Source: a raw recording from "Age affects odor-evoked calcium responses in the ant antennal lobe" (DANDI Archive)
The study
The authors image calcium in the antennal lobe of living clonal raider ants (Ooceraea biroi) given general odorants, alarm pheromones or paraffin oil solvent, to ask whether odour coding differs between ants about two weeks old (nurse-like) and two months old (forager-like).

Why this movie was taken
It is one recording of many, across ages, odours and two concentrations (3% and 48%). This worker was 61 days old and received 48% 4-methyl-3-heptanone (alarm pheromone), triggered from 2.4 to 7.4 s. GCaMP6s is in Orco-positive olfactory sensory neurons, whose axons end in the glomeruli. Right antennal lobe; up is lateral, right is anterior; the picture may be rotated or mirrored. Two-photon, 40 volumes 1.21 s apart, 0 to 47.18 s; 0.385 µm per pixel. Top row: mean of 4 planes 25-70 µm deep; bottom: 85-130 µm; glomeruli outside these planes are missed. Left: fluorescence; right: dF/F against the first 3 volumes (dark grey no change, brighter a rise, black a fall). Aligned in x and y only: depth shifts can give flicker or lobe-wide bright and dark mottling, and bleaching slow dimming. Contrast differs between the fluorescence rows.

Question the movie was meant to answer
Does calcium in the antennal lobe change after this odour in an older ant, and if so where, when and for how long?

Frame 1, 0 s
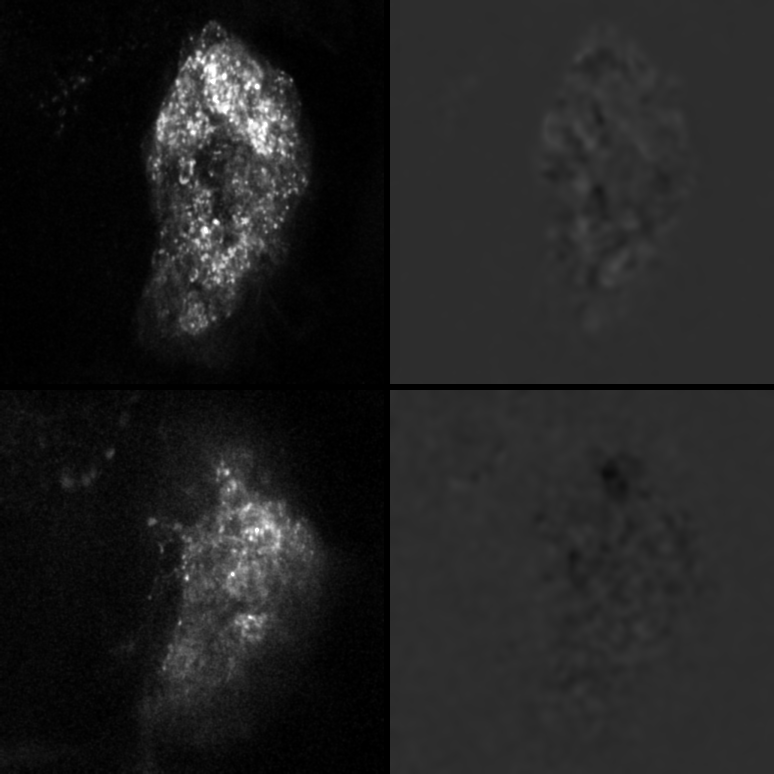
The Orco-positive olfactory sensory neurons of this 61-day-old, forager-age ant are at rest, with no odour yet delivered. Their cell bodies sit in the antenna; the filmed structure is the antennal lobe, where their axons end in glomeruli. In insects generally, axons of neurons expressing the same receptor converge on one or a few glomeruli, so an odour's identity becomes a spatial pattern of active glomeruli passed on to projection neurons. Odour binding opens receptor-Orco channels, spikes travel to the terminals, and calcium entering there brightens GCaMP6s, so this signal reports sensory input rather than the lobe's output.

Resting GCaMP6s already outlines the lobe: the superficial planes are packed with bright puncta, probably axon terminals and varicosities, around a dim core, while the deeper planes show more diffuse neuropil and a compact bright glomerulus-like cluster. Brightness here mixes indicator level, axon density and resting calcium, so it does not rank activity.

Change from baseline is near zero apart from fine mottling and a dip of about 10% at the lateral end of the deep lobe. This need not be a real fall in calcium: the baseline averages three volumes, so a patch that merely varies among them, through spontaneous firing or a depth shift, starts below its own mean. The alarm pheromone will test whether few or many glomeruli respond, and for how long.

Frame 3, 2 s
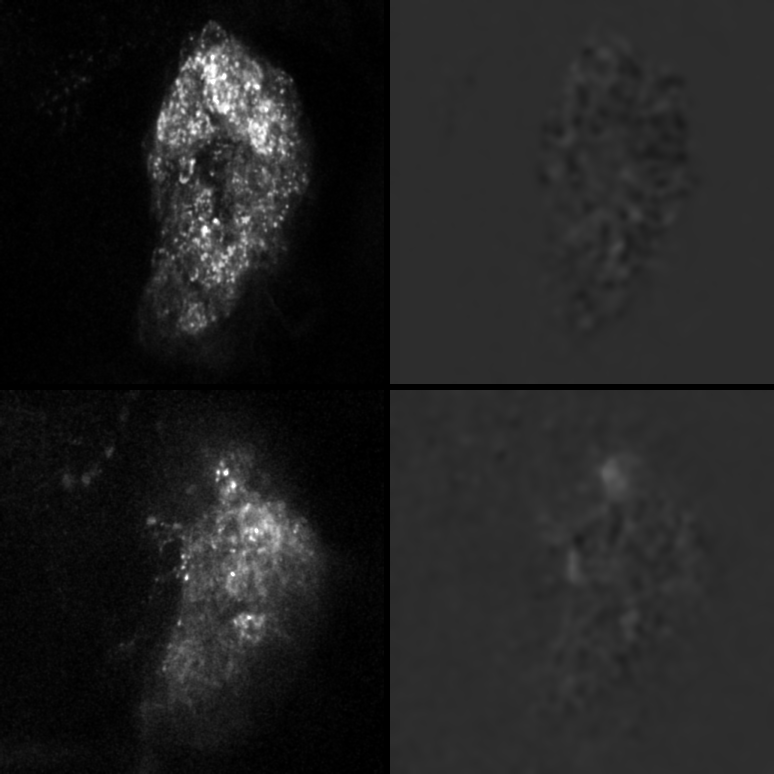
A small set of sensory axons in the deep lobe now gives more GCaMP6s signal, while the rest of the lobe stays at rest, but this change is probably too early to be the odour response. At the lateral tip, the glomerulus-sized patch that was about 10% below baseline at 0 and 1 s is now about 16% above it, and several of its puncta, faint before, stand out sharply in the raw fluorescence. A narrow strip on the posterior edge steps up in the same volume. The superficial planes show only mottling, and the compact glomerulus-like cluster is barely changed.

The odour valve is only now being triggered, and in other recordings from this study with the same trigger the first clear responses come near 5 s, once vapour has reached the antenna. A small depth shift, bringing tip puncta and edge strip into the sampled planes together, is therefore the likeliest cause; spontaneous firing is possible, and very fast sensory input less so. The baseline average includes this volume, so the step is larger than its dF/F suggests. A further rise once vapour arrives would favour odour.

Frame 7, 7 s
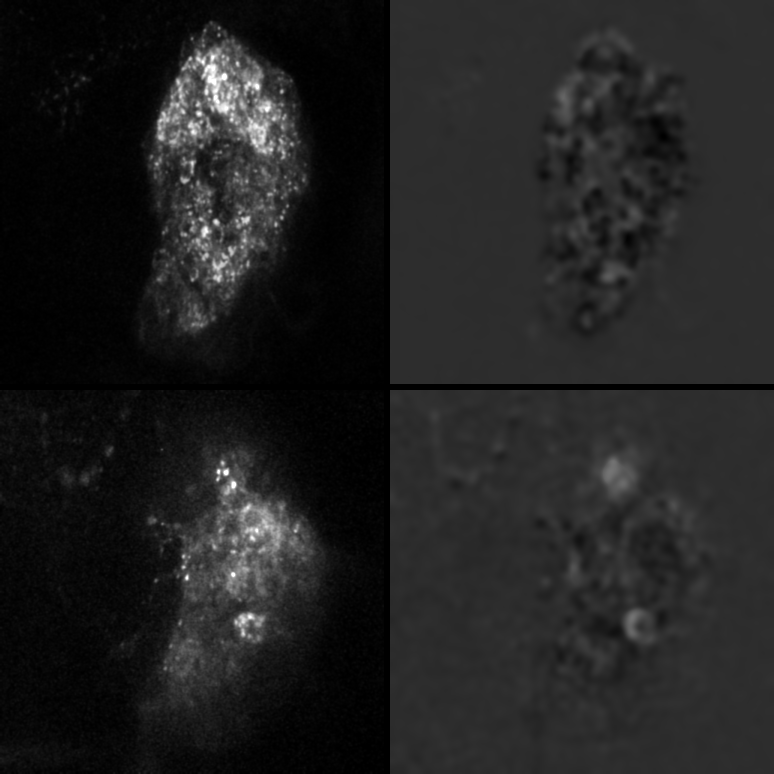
Sensory axons at two deep-lobe sites now carry a raised GCaMP6s signal, and a third, superficial site has just joined, late in the odour period. The compact glomerulus-like cluster is the clearest: a faint ring at 5-6 s strengthens to nearly 20% above baseline by 7 s. Starting 2-3 s after the trigger, it fits the travel time of vapour to the antenna, with GCaMP6s adding its own lag. In honeybees most glomeruli receive sensory axons in an outer cortex around a core free of them (PMC3807565), so the ring probably marks terminals around such a core. The lateral-tip patch grew until about 5 s and has since held near 30%. Part of that gain comes after vapour could arrive, so odour may contribute, but its first step came too early.

In the superficial planes a patch on the posterior-lateral edge rises from 6 s to about 20% by 7 s, nearly in step with the compact cluster, as a second responding glomerulus would. A small patch toward the medial end is weakly raised from about 5 s.

Most of the lobe shows no rise, consistent with the sparse alarm-pheromone coding reported in this species. The mottling deepens too, suggesting a depth shift or bleaching, so the edge patch is less certain than the compact cluster.

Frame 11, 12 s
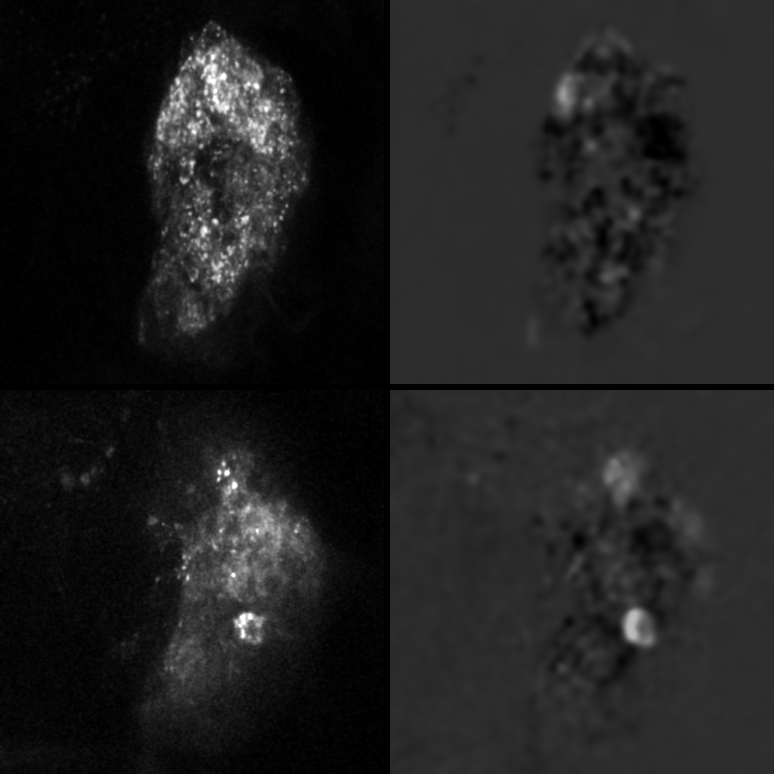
The sensory axons in the compact deep glomerulus keep gaining calcium after the odour trigger ends at 7.4 s, then level off. Their dF/F climbs steadily, about 10 percentage points per volume, from 18% at 7 s to 48% at 11 s, and is hardly higher at 12 s; the raw puncta brighten with it. The rim fills into a thick band, strongest on its posterior side, around a small dimmer core. If vapour reached the antenna 2-3 s after the trigger began, it would also leave late, so the climb to 11 s may be mostly the odour pulse itself plus GCaMP6s lag; lingering pheromone or continued firing then has to explain only what lasts beyond it. The lateral-tip patch holds near 30%, so neither site shows the decay that would mark offset.

The superficial posterior-lateral edge patch follows the compact glomerulus closely, from 20% at 7 s to about 40% by 11-12 s. That shared time course suggests a second glomerulus receiving the same odour-driven input.

Slow depth drift remains a rival explanation there, because an anterior superficial patch darkens as the edge patch brightens, and faint rises appear along the deep anterior edge. Such paired edge changes suit tissue shifting through the planes, but the darkening began by 4 s, before the edge patch rose.

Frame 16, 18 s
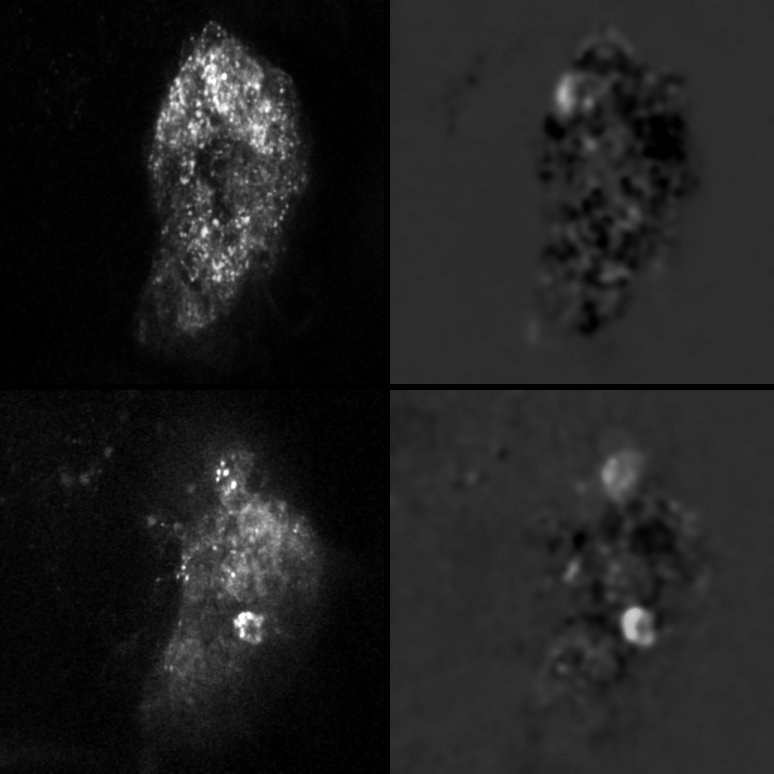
The sensory axons in the compact deep glomerulus have stopped gaining calcium and hold a plateau reached by about 13 s, so entry and clearance are roughly balanced more than 10 s after the trigger ended. Their dF/F has stayed at 49-54% since 13 s and forms a horseshoe, strongest posteriorly, around a dim core open toward the anterior side. GCaMP6s normally decays within a few seconds once firing stops, so residual pheromone or continued firing probably sustains the input, with little net adaptation; slow calcium clearance or a fixed depth offset is still possible.

The lateral-tip patch is far less steady. It peaks near 39% at 13 s, loses over a third of that within one volume, stays low to 17 s and jumps back by 18 s. Such steps, in step with mottling elsewhere and absent from the compact glomerulus, fit depth jitter better than falling and renewed input.

The faint deep anterior-edge rises have mostly faded while the glomerulus holds, so the two do not share a cause as simple as uniform drift. The superficial posterior-lateral patch still climbs slowly, to about 55%, matching the compact glomerulus in size and timing; dark tissue just medial to it keeps edge movement in play. The short streak at the deep posterior edge strengthens slightly from 16 s.

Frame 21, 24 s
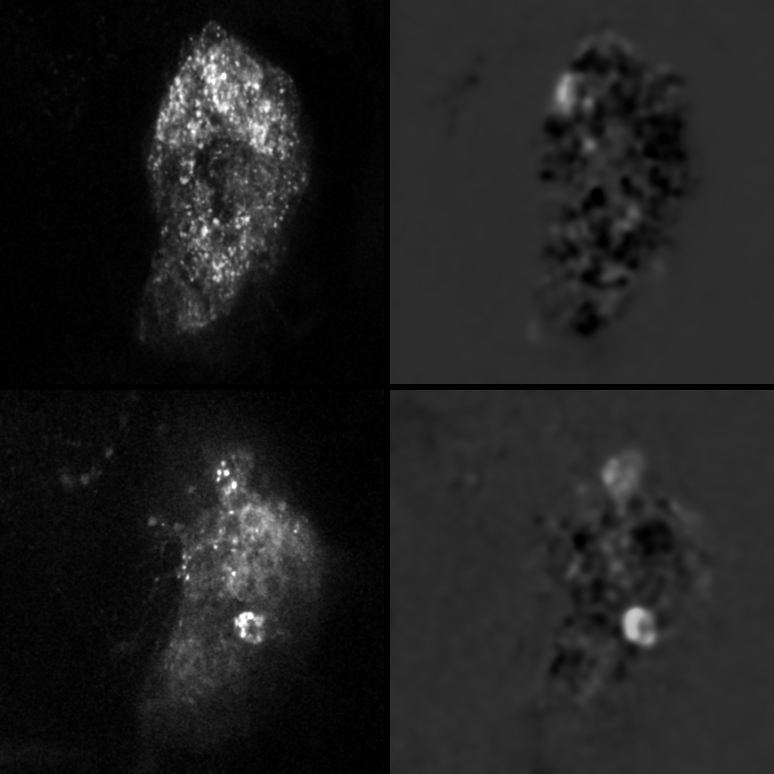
The sensory axons of the compact deep glomerulus still hold their raised calcium almost 17 s after the trigger ended. Their dF/F stays near its plateau, a few points higher at about 58%, while the medial neuropil around them darkens into negative mottling, so the elevation is local and not part of a lobe-wide brightening. Pheromone remaining on the antenna, or firing that outlasts it, would explain this; a fixed depth offset is less likely but not excluded, because this bright cluster is small and sharp-edged. The lateral-tip patch also persists, swinging between about 25% and 39%, so neither deep site has shown an offset.

The superficial posterior-lateral patch holds as well. It keeps about half its baseline brightness as extra signal over an unchanged area; it looks like a narrow crescent along the lobe margin because the tissue beside it is dark. Staying level with the compact glomerulus through onset, climb and plateau favours a shared odour-driven cause, though a shifted edge that then stayed put would look similar.

The deep posterior streak behaves differently: it fades from 22 s, so its late strengthening was not sustained input.

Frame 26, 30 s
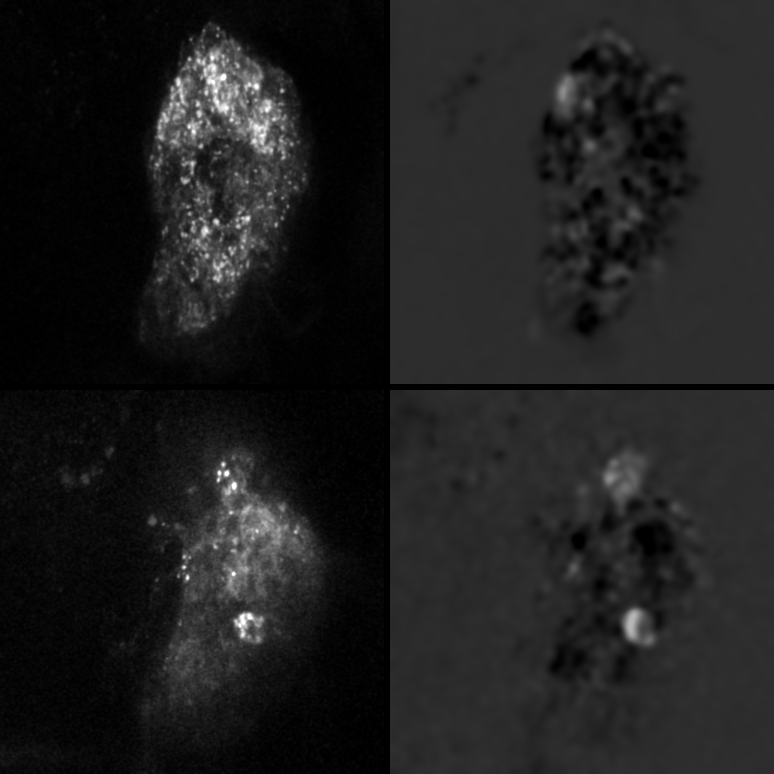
The sensory axons of the compact deep glomerulus keep all of their extra calcium through about 28 s, then lose roughly a third of it in two volumes, more than 20 s after the trigger ended. Their dF/F drops from 58% to 39% by 30 s. The anterior arm of the horseshoe falls almost to baseline, while the posterior band stays strongest; the raw puncta dim too. Calcium clearance may now be outpacing entry, because pheromone is leaving the antenna or firing is waning.

The superficial posterior-lateral crescent falls over the same volumes, from about 50% to 39%, as expected if both glomeruli are losing the same odour drive. But the rest of the deep lobe also dims by about 4% in this step, and neuropil medial and anterior to the compact glomerulus darkens, so a small depth shift probably contributes to its abruptness. The lobe-wide change is much smaller than the glomerulus's loss, unless this sharp-edged cluster is unusually sensitive to depth.

The lateral-tip terminals remain raised at about 27-34%, so the decay is not shared by all sites; different receptor affinities could separate offsets, or the tip signal may have another cause. No new site is recruited.

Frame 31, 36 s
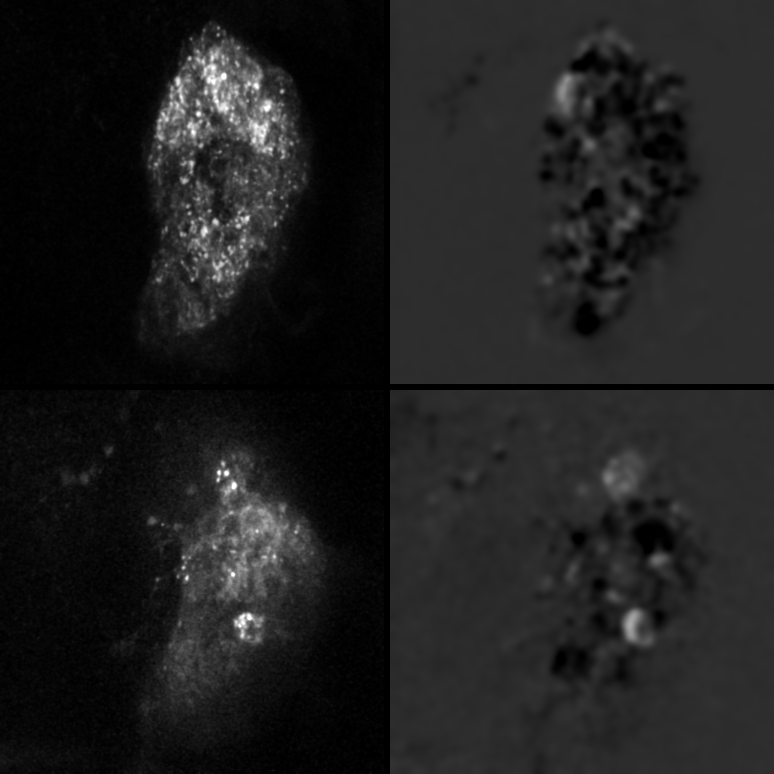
The sensory axons of the compact deep glomerulus still hold just over half of their plateau calcium almost 29 s after the trigger ended, so the drop at 29-30 s has not run on into a full offset. Their dF/F stays near its 30 s level through 34 s and slips from 39% to 31% by 36 s. The posterior band remains strongest, and the core and anterior arm are dimmer. Such slow loss fits a gradual fall in pheromone or firing better than an abrupt end of input, though bleaching could contribute.

The lateral-tip terminals also stay raised, but unsteadily. They brighten to nearly 40% from 31 to 34 s and fall to 23% at 36 s, a swing similar to earlier ones and so not yet a decay.

A small anterior spot appears in the deep lobe from about 33-34 s, just medial to a persistently dark patch. That bright-dark pairing suggests tissue shifting through the planes; a late-activated glomerulus is less likely. The superficial crescent holds near 40%, again level with the compact glomerulus, which fits two odour-driven inputs fading slowly together.

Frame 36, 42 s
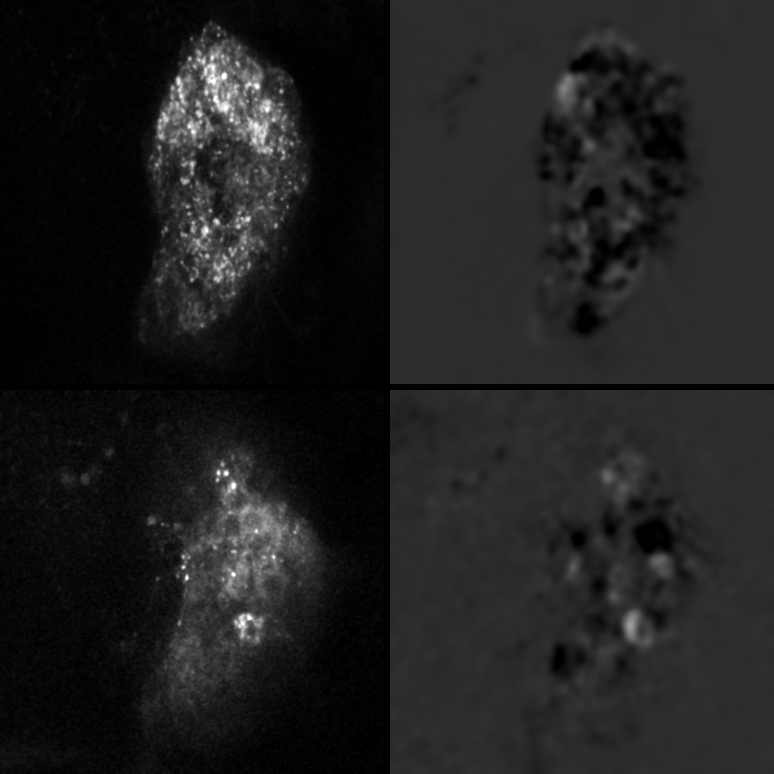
The compact deep glomerulus is losing calcium again, almost 35 s after the trigger ended. Its dF/F recovers briefly to 38% at 38 s, drops to about 25% by 40 s and then holds, leaving under half of its plateau; the posterior band is still strongest. A second loss after that of 29-30 s fits input that is waning in earnest, as pheromone leaves the antenna or firing falls. Depth shifts probably shape the steps, and bleaching may add to the slow trend.

The lateral-tip terminals fade as well, from about 23% at 36 s to 10% at 42 s. Their anterior part is close to baseline, and the posterior side keeps less than half of the rise it had at 34 s. If this continues it would be the tip's first real decay; depth movement is as likely, since this site has fluctuated before.

The small anterior deep spot has persisted and broadened, so it is not one-frame flicker, but its unchanged dark neighbour still favours tissue shift over late recruitment. The superficial crescent slips only from about 40% to 34%, so it outlasts the compact glomerulus's second drop; different receptor affinities or independent movement at the two depths could separate them.

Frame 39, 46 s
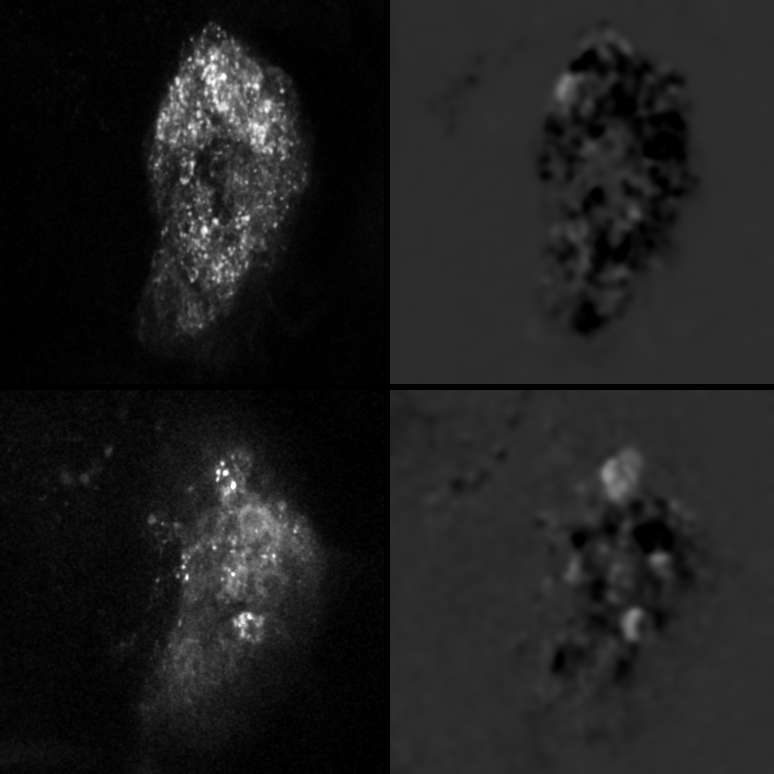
The compact deep glomerulus keeps losing calcium almost 39 s after the trigger ended, while the lateral-tip signal returns. The glomerulus's dF/F has stepped down to about 17%, less than a third of its plateau. The core and anterior rim are at baseline and only a posterior crescent remains, near 36%. Waning pheromone or firing is the simplest reading of this long decline; tissue movement may add to the latest step.

The lateral tip moves the opposite way, so its fade at 42 s was not the start of a lasting decay. Its dF/F rises stepwise from 44 to 46 s until nearly the whole glomerulus-sized patch is raised to about 34%, and its raw puncta brighten. Renewed firing could do this, but a depth shift is at least as likely: small structures outside the lobe darken over the same volumes, and a round glomerular outline sharpens in the deep lobe just medial to the tip.

The superficial crescent also declines, to about 29%. Near the end of the recording, then, the compact glomerulus and the crescent are well down from their peaks without a complete offset, and most of the lobe shows no convincing response.

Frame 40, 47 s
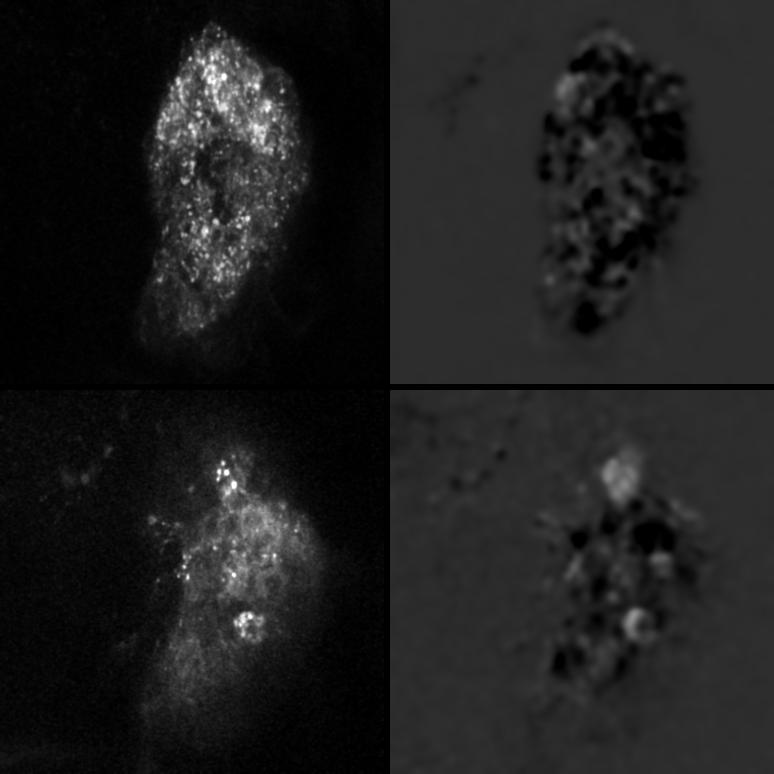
The compact deep glomerulus ends the recording with its sensory axons still slightly above baseline, almost 40 s after the trigger ended. Its mean dF/F is about 18%, roughly a third of its plateau. The posterior crescent of 46 s widens faintly toward a ring as the other parts of the rim return to baseline or just above, and raw puncta encircle a dark core. Faint streaks appear along both lobe edges in the same volume, so a small depth shift explains the widening better than renewed firing; the overall level does not recover, so the long decline stands. The lateral-tip terminals stay raised near 35%, while the superficial crescent falls to about 23%.

Overall, this older ant's lobe shows one convincing deep site, the compact glomerulus, rising from about 5-6 s to a plateau by 13 s and declining from 29 s. The superficial posterior-lateral patch follows much the same course and is a probable second site. The lateral tip is doubtful, because it began to rise before vapour is likely to have arrived and then fluctuated in steps. Lingering pheromone or prolonged firing could sustain the signals, but one trial without a solvent control cannot exclude some drift, nor show an effect of age.

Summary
Orco-positive sensory neurons detect odour in the antenna and send spikes to axon terminals in glomeruli of the antennal lobe. Calcium entering those terminals brightens GCaMP6s, so the movie reports sensory input, not the lobe's output. At 0-1 s the lobe was near rest. Terminals in a compact deep glomerulus began to respond at 5-6 s, as a faint ring. They climbed steadily from 7 to 11 s and held a plateau of 50-58% dF/F from about 13 to 28 s. They then lost signal in steps, at 29-30 s, 40 s and 44 s, to about a third of the plateau at 47 s. A superficial patch on the posterior-lateral edge followed much the same course, from 6-7 s to about 55% at 18 s and 23% at the end. A patch at the deep lateral tip stepped up at 2 s, grew until about 5 s, then fluctuated, fading at 42 s and recovering by 46-47 s. Most other neuropil showed no convincing rise. Lingering pheromone or prolonged firing probably sustained the signals; depth drift and bleaching altered parts of the lobe and probably sharpened the late steps.

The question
Yes, with limits. Calcium rises locally after the alarm pheromone in this older ant, most convincingly in the compact deep glomerulus, from 5-6 s to beyond 47 s, with a partial but incomplete offset. The same ant's glomerulus also rose, for tens of seconds, to the related alarm pheromone 4-methyl-3-heptanol, and a 60-day-old ant given this odour showed two similarly placed deep sites, rising together from about 5 s. The superficial posterior-lateral patch is probably a second response: it rose again, more weakly, at the same place from about 7 s in this ant's other 4-methyl-3-heptanone trial, although dark neighbouring tissue leaves some doubt. In that other trial the compact glomerulus did not clearly rise in the planes shown, which had shifted. The lateral tip is doubtful: its 2 s step precedes the roughly 5 s onset in other recordings, it changed little or only briefly in the ant's other two trials, and its swings resemble depth jitter. Without solvent trials or young ants, this cannot prove odour specificity or an age effect.

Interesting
1. The compact glomerulus's extra calcium lies mainly in its rim, strongest posteriorly, around a dim core. Honeybee glomeruli mostly have sensory terminals in an outer cortex around a core free of them (PMC3807565), so terminals may be arranged likewise here, or only part of the glomerulus may receive active input. The pattern is clear, its cause moderately certain. Co-labelling sensory axons and projection-neuron dendrites, with finer depth sampling, would test it.

2. A deep glomerulus and a superficial patch rise, hold and fall with nearly the same time course (correlation 0.92), outlasting the 5 s trigger by about 40 s. They may share the odour's arrival and slow clearance at the antenna, so the pheromone's presence would be represented long after the pulse. A similarly slow decay followed 3-hexanone in another ant, so persistence need not be special to the pheromone. Confidence is moderate. Measuring vapour at the antenna and flushing it quickly would separate lingering odour from prolonged firing.

3. A patch of anterior deep neuropil darkens gradually from about 6 s, to roughly 28% below baseline at 47 s, against about 10% for the rest of the deep lobe. Presynaptic inhibition could lower terminal calcium there, but drift or bleaching is likelier, because the deep lobe also darkened progressively in the ant's other trials; confidence in inhibition is low. A calcium-insensitive reference label, solvent trials and GABA-receptor blockers would separate these.

